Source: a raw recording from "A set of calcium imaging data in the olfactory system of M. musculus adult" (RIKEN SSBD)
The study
The authors use in vivo two-photon GCaMP imaging of olfactory sensory neurons, their axon terminals in bulb glomeruli, and mitral/tufted cells, to compare activity during nasal airflow (natural breathing, artificial sniffing or continuous flow) and during odors at several dilutions.

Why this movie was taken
It is one trial of many, with acetophenone 1:100 (from the file label) given for 12 s to a living, tracheotomized mouse under artificial sniffing, about one cycle per 0.6 s (inferred). GCaMP3 (brighter when calcium rises) is in mitral/tufted cells, inferred to be dendrites in glomeruli. Both panels show the same 465 x 24 µm strip, 0.66 µm per pixel, enlarged 3x. Top: fluorescence in gray, lightly smoothed. Bottom: dF/F against the 48-53 s mean, 4 µm blur: black no change, red +30%, yellow +80%, white +150% or more, blue -25%, cyan -50%. There are 259 frames, 0.108 s apart, each the mean of 3 scans, covering 48.0-75.9 s of an 81 s recording. Stimulus times were not recorded; onset near 55 s is inferred from other trials, so the end would be near 67 s. Motion and bleaching are uncorrected; detector offset is not subtracted.

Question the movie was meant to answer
Does mitral/tufted calcium signal change around the odor exposure, where along the strip, in which direction, and is any change related to the sniff cycle?

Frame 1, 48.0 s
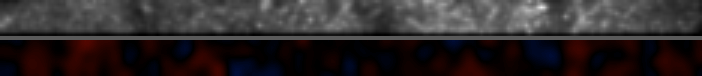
Mitral and tufted cells, the output neurons of the olfactory bulb, rest here before the inferred odor onset, with GCaMP3 reporting calcium in what are probably their dendritic tufts. Each principal cell normally sends one apical tuft into a single glomerulus, where axons of sensory neurons sharing one receptor type release glutamate onto it. Periglomerular and short-axon cells, and granule cells deeper down, inhibit the principal cells, so an odor can raise calcium in some glomeruli and lower it in others. Sniffing matters because it delivers odor in pulses, and in other work many sensory neurons also respond to airflow pressure itself. The tracheotomy separates nasal flow from breathing, so acetophenone will arrive on an imposed rhythm of about 0.6 s.

The labelled neuropil forms speckled domains roughly 90 to 150 µm long, parted by dimmer gaps that are probably glomerular borders or vessels; the domains are of a size to hold one or two glomeruli each. Calcium sits near baseline, since the deviations are weak, patchy and of both signs, mostly well under 30%, and they do not follow whole domains. Such patches could be detection noise, slight motion or sniff-locked activity; one frame cannot separate these.

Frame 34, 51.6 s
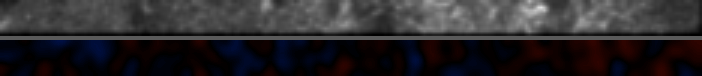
The mitral and tufted cells stay at rest before the inferred odor onset: no domain holds a sustained calcium rise or fall, and most of the tuft neuropil flickers within a few percent in both directions. The brightest domain, past the wide dark gap, is the exception. Its tufts rise and fall together about once every 0.6 s, by roughly 4% either side of baseline, with highs near 49.3, 49.9, 50.4 and 51.0 s and a clear dip at 50.7 s between the last two.

This rhythm matches the imposed sniff, although no odor has arrived. In other work, sensory axons and mitral and tufted cells lock to the sniff without odor, partly through mechanosensation of airflow [PMC7378796], so this glomerulus probably receives airflow-driven glutamate at each cycle. Tissue movement is the main rival: the processes jerk by under 1 µm, but at a slightly shorter interval of about 0.55 s, so they drift against the calcium pulses and do not readily explain them. At 50.4 s the last domain is also raised, by about 4%, without a lasting rhythm. An odor response must be larger or last longer than these fluctuations.

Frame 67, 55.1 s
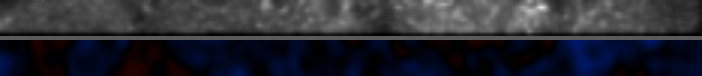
The mitral and tufted tufts in the last domain, past the narrow dark gap beside the brightest tufts, now lose some calcium signal together. Their fall begins around 53.4 s, covers the domain by 53.9 s, is deepest at 54.5 s, at about 11% beside the gap and 5% beyond it, and largely remains at 55.1 s. It stops sharply at the gap while the neighbouring bright domain keeps its average near baseline, which argues against uniform bleaching and suggests a glomerular unit, though local motion remains possible.

The tufts are probably receiving less excitatory drive or more inhibition from periglomerular cells, which would reduce spiking and calcium entry. The fall begins well before the inferred onset near 55 s, so it is probably spontaneous. It spans almost three sniffs, so it is not a cycle-by-cycle signal.

The bright domain instead continues its small pulses of about 4% either side of baseline, with highs near 51.7, 52.3, 52.9, 53.4, 54.1 and 54.6 s, as expected if sniff airflow drives it without odor. The first domain rises by only about 5% near 52.2 s and does not hold it.

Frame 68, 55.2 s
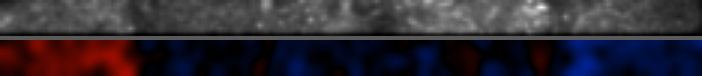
The mitral and tufted tufts in the first domain, at the end opposite the suppressed one, now raise calcium together, probably the start of their acetophenone response. Within one 0.108 s frame, GCaMP3 there goes from near or slightly below baseline to mostly about 7-18% above it. The rise fills the whole 90 µm domain and stops at the dim gap, while the adjoining tufts stay near or slightly below baseline. That border fits one glomerulus, or a similarly tuned pair, whose sensory axons have begun releasing glutamate, depolarizing the tufts and admitting calcium through NMDA receptors and voltage-gated channels.

The timing matches the inferred onset near 55 s, and the step is larger and more uniform than the earlier flicker. One frame cannot yet exclude a brief spontaneous or airflow-driven burst, or show sniff locking. The last domain remains modestly reduced; because its fall began almost 2 s earlier, this activation cannot have triggered it.

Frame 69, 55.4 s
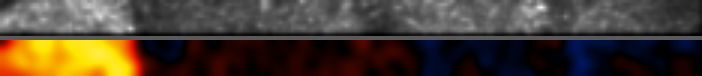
The mitral and tufted tufts in the first domain are now strongly and synchronously excited. In about 0.1 s their GCaMP3 signal climbs from roughly 7-18% to mostly 60-85% above baseline, with less at the outer end, and the neuropil itself is plainly brighter. A rise this fast fits a concentrated glutamate volley from sensory axons, probably from one sniff's odor pulse. Backpropagating spikes, glutamate spillover and gap junctions may recruit the tufts together, and GCaMP3's nonlinearity probably steepens the apparent rise.

The response still stops at the dim gap. Tufts beyond it change by only a weak, patchy amount within the earlier flicker, so strong drive stays in this glomerulus or similarly tuned pair. This size makes flicker an unlikely explanation and an acetophenone response more convincing, though sniff locking remains untested.

The last domain has largely returned toward baseline, with a dip left beside its gap, so its earlier fall does not yet look like sustained odor inhibition.

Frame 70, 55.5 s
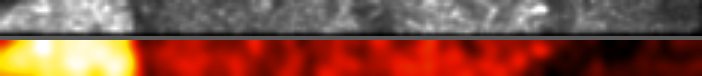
The mitral and tufted cells of the middle domains now join the response, about 0.15-0.2 s after the first domain. Within one frame, their tufts go from near baseline to mostly 15-30% above it, including the bright domain past the wide gap. The first domain climbs further, to about 90-140%. Its apparent lead at 55.4 s was therefore partly a difference in timing.

The delay is shorter than one 0.6 s sniff, so a single odor pulse could recruit all of them. In other work, odor-evoked onset latencies spread over about 150 ms between glomeruli but are much tighter within one [PMC6397951]. The first glomerulus probably has more sensitive receptors that drive its tufts sooner and harder, while weaker input or early inhibition delays the others. The rise also crosses the dim gaps, so out-of-focus neuropil or a small focal shift may contribute. The last domain stays below about 10%, which argues against a uniform brightness change and suggests it receives little net excitation so far.

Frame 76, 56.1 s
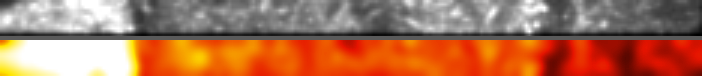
The first domain's mitral and tufted cells now respond in two pulses, the first hint of sniff locking. Their calcium peaks near 55.6 s at about 130%, sags to about 105% at 55.8 s, then climbs again, reaching about 150% or more across most of the domain by 56.1 s. The second upstroke comes about 0.6 s after the first, one imposed sniff. GCaMP3 probably decays too slowly to clear between pulses, so the second volley builds on the first.

The middle and bright domains peak later, at roughly 60-85% near 55.8 s, and fall to about 45-55% while the first domain rises again. This opposite timing makes a shared focal shift or contaminating glow unlikely and supports glomerulus-specific latency. Their decline probably reflects fading input between sniffs plus local inhibition.

The last domain also shows two steps: a weak pulse of about 10-17% near 55.7 s, then a larger rise to about 20-35% at 56.1 s, so it is weakly recruited by the first sniff and more strongly by the second. Two pulses cannot yet establish a rhythm.

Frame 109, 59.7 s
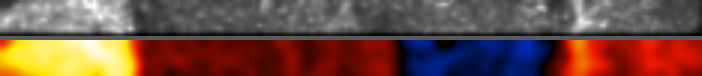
The mitral and tufted cells now pulse with each imposed sniff while their responses separate by glomerulus. The first domain's calcium peaks near 56.6, 57.3, 57.8, 58.5, 59.1 and 59.7 s, once per 0.6 s, as expected if each inhalation brings odor and a fresh volley of sensory-axon glutamate. Its peaks fall from about 140% to 105% and its troughs from about 105% to 65%, consistent with sensory adaptation and feedback inhibition. The last domain pulses nearly in step and strengthens, to highs of about 35%, with 60% or more in processes along its gap at 57.9 s, then eases. The middle tufts pulse about a quarter second later and decay to about 10-20%.

Tufts in the bright domain lose their excitation, reach baseline by 57.3 s, and stay roughly 5-10% below it from 57.9 s. Periglomerular or granule-cell inhibition may outlast their sensory drive. Lost glutamate input is an equal candidate, since in other work suppressed mitral/tufted calcium was nearly always accompanied by suppressed glutamate release [PMC8059884].

These opposite changes at stable borders argue against bleaching or a shared focal shift.

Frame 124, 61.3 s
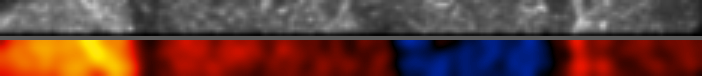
The mitral and tufted cells of the first and last domains keep rising and falling together once per imposed sniff. The first domain peaks near 60.3 and 60.9 s at about 95-100% above baseline, with troughs of about 55-60% at 60.0, 60.6 and 61.2 s, so the spacing is close to 0.6 s. The last domain follows within about 0.05 s, from highs of roughly 25-45% to about 15%. Each inhalation probably renews glutamate release; between pulses, calcium clears and inhibition cuts spiking. The low 61.3 s values are thus a trough, not further adaptation.

The middle tufts move oppositely, with highs of about 20% at 60.6 and 61.2 s, close to the first domain's troughs, perhaps a later sniff phase. Slight tissue movement contributes to flicker, but fine structure barely changes during the last drop. The bright domain stays suppressed by roughly 10%, so its suppression is sustained.

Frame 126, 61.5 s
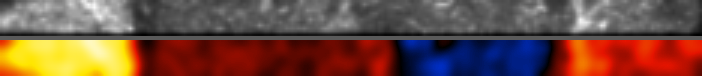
The first and last domains' mitral and tufted cells are excited together again, as expected if the next sniff brings a new odor pulse. In the first domain, GCaMP3 rises from about 50-70% to 75-110% above baseline, mostly within the first 0.1 s. The last domain climbs over both steps, from about 15% to 25-40%, and slightly higher beside its gap. This high follows the one at 60.9 s by about 0.6 s, one imposed sniff, and probably reflects a new volley of sensory-axon glutamate.

The middle tufts move the other way, easing from about 17% to 15%, which weakly supports a different sniff phase. The bright domain stays about 11-12% below baseline without a pulse of its own at this phase, so its suppression outlasts a sniff. Fine structure stays in place, making movement an unlikely cause, though the airflow itself is not recorded here.

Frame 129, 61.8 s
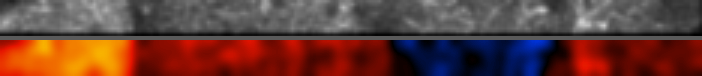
The mitral and tufted cells of the first and last domains finish another pulse, completing a low-high-low cycle from 61.2 to 61.8 s. The first domain's GCaMP3 signal falls stepwise from about 75-110% to 40-65% above baseline, and the last domain's from about 25-40% to 10-20%, staying higher beside its gap. The 0.6 s between troughs matches the imposed sniff. Sensory-axon glutamate release probably wanes between odor pulses while local inhibition cuts spiking, but the first domain's remaining signal shows that calcium and the indicator do not clear fully.

The middle tufts again move oppositely, climbing from about 15% to 20%, as they did at the previous trough. The bright domain moves with them, its suppression easing from about 12% to 7%. This repeat strengthens the case for a later response phase in these glomeruli or for release from inhibition, and it shows that a sniff rhythm survives weakly inside the suppressed domain. Fine structure largely holds its place as the signals change.

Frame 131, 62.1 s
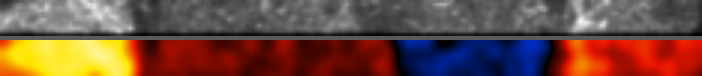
The first and last domains' mitral and tufted cells begin another shared excitatory pulse, the third high in a row at 0.6 s spacing (60.9, 61.5, 62.1 s), which strengthens the case for sniff pacing. GCaMP3 in the first domain climbs over both steps, from about 40-65% to 70-110% above baseline. The last domain goes from 10-20% to about 25-35%, and nearer 40% beside its gap. Each imposed inhalation probably brings fresh odor and a new volley of sensory-axon glutamate. The first domain nearly regains its previous height, so any adaptation over these few sniffs is slow.

The middle tufts again move oppositely, easing from about 18% to 14%, and the bright domain's suppression deepens with them, from about 7% to 11%. This repeated alternation could be a later response phase or inhibition recruited by each volley. Opposite changes across stable borders make a uniform focal shift unlikely, though uneven breathing-linked movement remains possible.

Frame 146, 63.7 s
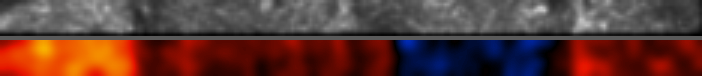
The mitral and tufted cells of the first and last domains keep pulsing with every imposed sniff. The first domain's GCaMP3 reaches about 90% above baseline at 62.1 and 62.7 s and about 85% at 63.3 s, and falls to about 50% at 62.5, 63.0 and 63.7 s. No sniff is skipped. The last domain follows each one, between about 12% and 25%, and between 20% and 38% beside its gap. Peaks and troughs sink only slightly, so sensory drive is fading slowly at most.

The middle tufts again alternate weakly, between about 11% and 17%, highest near the first domain's troughs. The bright domain moves with them: its suppression eases to about 5-7% near 62.3 and 63.6 s and deepens to about 11% between. This fits either a later sniff phase in these glomeruli or inhibition that waxes with each volley.

The tissue jerks by under 1 µm near some troughs, which could add a little to them, but much of each fall comes while the processes hold still.

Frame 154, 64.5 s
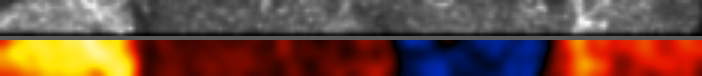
The mitral and tufted cells of the first and last domains pass through one full cycle, here followed closely enough to show its shape. The first domain's GCaMP3 climbs from about 47% to 85% above baseline by 63.9 s, returns to 47% by 64.2 s, then rebounds to 85% at 64.5 s. The last domain follows, between about 12-25% and 25-40%. Highs about 0.6 s apart fit renewed glutamate volleys at each sniff.

The middle tufts again alternate weakly, highest near 17% at the 64.2 s trough, and the bright domain's suppression is least just before it, at 64.1 s. These fit a later sniff phase or inhibition recruited by each volley.

Fine structure also shifts by under 1 µm at the 64.2 s trough, so breathing-linked movement is a rival for part of the rhythm. However, the first domain has already lost most of that pulse, falling from about 85% to 60%, while its processes are still in place, so a genuine calcium decline underlies the trough. The sustained excitation and suppression survive at both phases.

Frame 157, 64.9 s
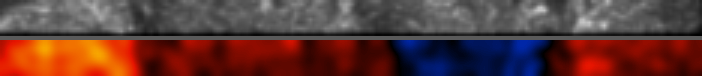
The mitral and tufted cells of the first and last domains relax from another pulse, with the same time course as in the previous cycle. GCaMP3 in the first domain falls in near-equal steps from about 85% to 46% above baseline, and in the last from about 30% to 15%, staying highest beside its gap. This low follows the 64.2 s trough by about 0.65 s, near one imposed sniff, so sensory-axon glutamate release probably wanes between odor pulses while feedback inhibition limits spiking and calcium is cleared.

The processes shift by about 1 µm at 64.7-64.9 s, but the first step of the decline, which comes while they hold still, is as large as the next one. Movement therefore adds little, and a genuine calcium decay carries the fall. The trough matches the one before, so adaptation has largely levelled off.

The middle tufts gain weakly, to about 12-14%, while the bright domain's suppression eases slightly, from about 10% to 8%, still outlasting the pulse.

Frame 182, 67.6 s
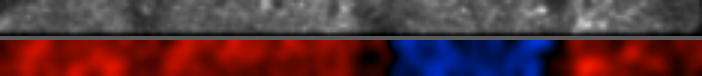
The first domain's mitral and tufted cells lose most of their excitation, probably because acetophenone is ending, close to the inferred offset near 67 s. Until then they pulse with every sniff, with GCaMP3 highs of about 78% above baseline at 65.1, 65.7, 66.3 and 66.9 s and troughs near 44%. After the full-sized high at 66.9 s the signal only falls, to 31% at 67.3 s and 20% at 67.6 s. The next pulse, due near 67.5 s, does not come, so sensory-axon glutamate release has probably stopped while calcium is pumped out. The abrupt stop after equal pulses fits odor withdrawal better than adaptation.

The last domain shares the highs but ends near 13-19%, no lower than its usual troughs, and the middle tufts hold about 15-20%. The weak rise in the wide gap fades from about 12% to 4%, so that neuropil also follows the odor. The bright domain stays about 12% below baseline, so its suppression has not lifted. The divergence across borders is something bleaching or a uniform focal shift would not produce.

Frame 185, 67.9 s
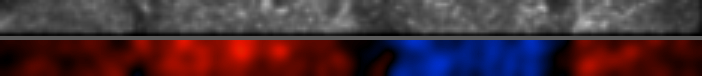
The first domain's mitral and tufted cells almost finish returning to rest, probably because acetophenone no longer drives them. Their GCaMP3 signal falls in shrinking steps from about 20% to 7% above baseline, the largest within the first 0.1 s. A slight change in fine structure accompanies that first step, but the decline continues while processes hold still, fitting calcium extrusion and indicator decay after glutamate release stops. The whole fall since 67.0 s is close to a single exponential of about 0.45 s, similar to the rate of decline between earlier pulses, so those declines needed no movement to explain their speed. No rebound appears by 67.9 s, a full second after the last high, which makes an ordinary trough between sniffs unlikely.

The last domain eases slightly, to about 5-18%, also without a clear pulse, and the wide gap reaches baseline. The middle tufts instead hold about 10-20%, so their calcium outlasts the first domain's excitation; weak recurrent glutamate release or reduced inhibition could sustain it. The bright domain stays about 13-15% below baseline. Shutdown is therefore glomerulus-specific, though the stimulus offset remains inferred.

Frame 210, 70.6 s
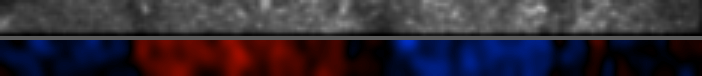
The mitral and tufted cells settle into different after-states once acetophenone drive has probably ended. The first domain's tufts reach baseline by 68.3 s and stay roughly 4-5% below it from 69 s, with no rebound over more than four sniff periods. This makes odor offset, rather than a deep trough, the likely cause of their collapse. Lingering inhibition, reduced sensory-axon release or spike afterhyperpolarization could produce the undershoot, though bleaching could contribute to so small a dip. The last domain also returns to patchy baseline by 68.3 s.

The bright domain's suppression is deepest near 68.1 s, at about 16%, then slowly lifts to an average of about 6-7% by 70.6 s. A small rhythm grows on top of it: the tufts ease to 7% below baseline at 69.7 s and 4% at 70.2 s, with dips to about 11% between and after. This resembles the airflow-locked pulsing seen before the odor, so suppression is waning and resting sniff drive is probably returning.

The middle tufts hold about 10-20%, although the wide gap beside them is back near baseline. Persistent recurrent or sensory excitation could sustain their calcium; slow focal drift remains possible.

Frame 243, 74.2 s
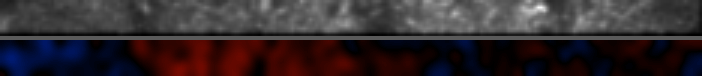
The bright domain's mitral and tufted cells recover from suppression and regain their resting sniff rhythm. Averaged over sniffs, their GCaMP3 signal climbs gradually from about 6% below baseline at 70.6 s to baseline by about 72 s, roughly 5 s after the inferred odor offset. On top of this they pulse every 0.6 s by about 4% either side, with highs at 70.8, 71.4, 72.1, 72.6, 73.2 and 73.8 s; the dips between are part of this cycle. The processes jerk at a shorter interval, so movement does not readily explain the rhythm. Airflow-driven glutamate input has probably returned as inhibition fades or as sensory axons recover.

This recovery argues against bleaching as the cause of that suppression, and makes uniform bleaching a weaker explanation for the first domain's dip. The first domain's tufts remain roughly 5% low, perhaps through lingering inhibition or reduced sensory-axon release.

The middle tufts stay raised but fade, from about 10-20% near 71.4 s to 5-12% by 74.1 s. The wide gap gains about 5% as they fade, so one shared focal drift does not readily explain both. The last domain only flickers around baseline, without a clear sniff-paced pulse.

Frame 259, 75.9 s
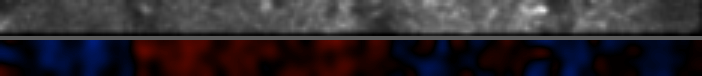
The mitral and tufted cells remain in their post-odor states, with no sign of another odor response. The bright domain's tufts keep pulsing with the sniff, from about 2% below baseline to 7-8% above it, with highs at 74.5, 75.0 and 75.6 s. At each high the processes are in place; the small tissue jerks come at 74.2, 74.8 and 75.3 s, about a quarter second earlier. Airflow-driven spiking is therefore a likelier cause than focal movement. The pulses are as large as before the odor, and their average is slightly above baseline, which confirms recovery from suppression.

The first domain's tufts stay about 5% low and almost flat, although the tissue still moves. Movement of this kind therefore does not readily explain their much larger swings during odor, which favors a real sniff-paced response there; recorded airflow would be needed to assign the phase of each breath.

The middle tufts have faded to about 5-10% above baseline, so their excitation is slowly ending. The last domain only flickers near baseline.

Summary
Mitral and tufted cells receive glutamate from sensory axons in glomeruli, while periglomerular and granule cells inhibit them. GCaMP3 reports the resulting calcium, here probably in their dendritic tufts. Before odor, the bright domain already pulsed by about 4% every 0.6 s, while the other domains only flickered and the last dipped briefly. At 55.2 s the first domain began to rise, and it exceeded 60% by 55.4 s. The middle and bright domains joined at 55.5 s, and the last domain rose weakly from 55.6 s and more strongly from 56.1 s.

Responses then diverged. The first domain reached about 150%, then pulsed once per 0.6 s sniff, 20 times in all, its peaks sinking from about 140% to 78% and its troughs to about 44%. The last domain pulsed nearly in step, between about 10% and 35%, more beside its gap. The bright domain turned from excitation of up to 85% to roughly 10% suppression. After its 66.9 s pulse the first domain decayed without another, probably at odor offset, and settled about 5% below baseline. The last domain reached baseline by 68.3 s and the bright domain by about 72 s, while the middle tufts stayed 10-20% raised and faded to 5-10%.

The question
The movie largely answers this. Calcium changes around the inferred odor period, in both directions and within stable borders. The first domain is strongly excited and the last weakly (55.5, 61.8, 64.9 s). The bright domain is briefly excited at 55.5 s, then suppressed (61.8, 64.9 s). The middle tufts rise and outlast the odor. Sniff coupling is strong: the first and last domains pulse every 0.60 s, matching the imposed sniff, and the middle tufts pulse about 0.26 s later. The tissue also jerks by about 1 µm, but at its own rate (about 0.55 s before odor), and in a repeat trial where its rhythm stayed out of step the calcium pulses were just as large, so movement is not their cause. Three repeat trials of this field show the same pattern. Airflow and stimulus times were not recorded, so the phase of inhalation is unknown.

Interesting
1. The bright domain's tufts pulse with the sniff before odor, as airflow-driven cells do in other work [PMC7378796]. Odor excites them, then suppresses both their mean and their rhythm, from about 4% to 2%; both recover about 5 s after the inferred offset. I am sure of the switch, but not of its cause: inhibition is possible, but in other work suppressed mitral/tufted calcium nearly always came with less glutamate input [PMC8059884]. Imaging glutamate or sensory axons in the same glomerulus would separate these.

2. The first domain leads the middle and bright domains by 0.15-0.2 s at onset, in all four trials, and the middle tufts stay about half a sniff behind it during the odor. Glomeruli can differ in latency by about 150 ms [PMC6397951], but receptor sensitivity as the cause is a guess. Weaker odor should lengthen the delays.

3. The middle tufts stay raised for about 8 s after the first domain collapses. Focal drift is unlikely, because the repeat trials show it too and the wide gap falls to baseline at offset. Glutamate release that returns slowly to baseline after odor is known in some glomeruli [PMC8059884], and recurrent excitation could also do this. Imaging glutamate here would decide.

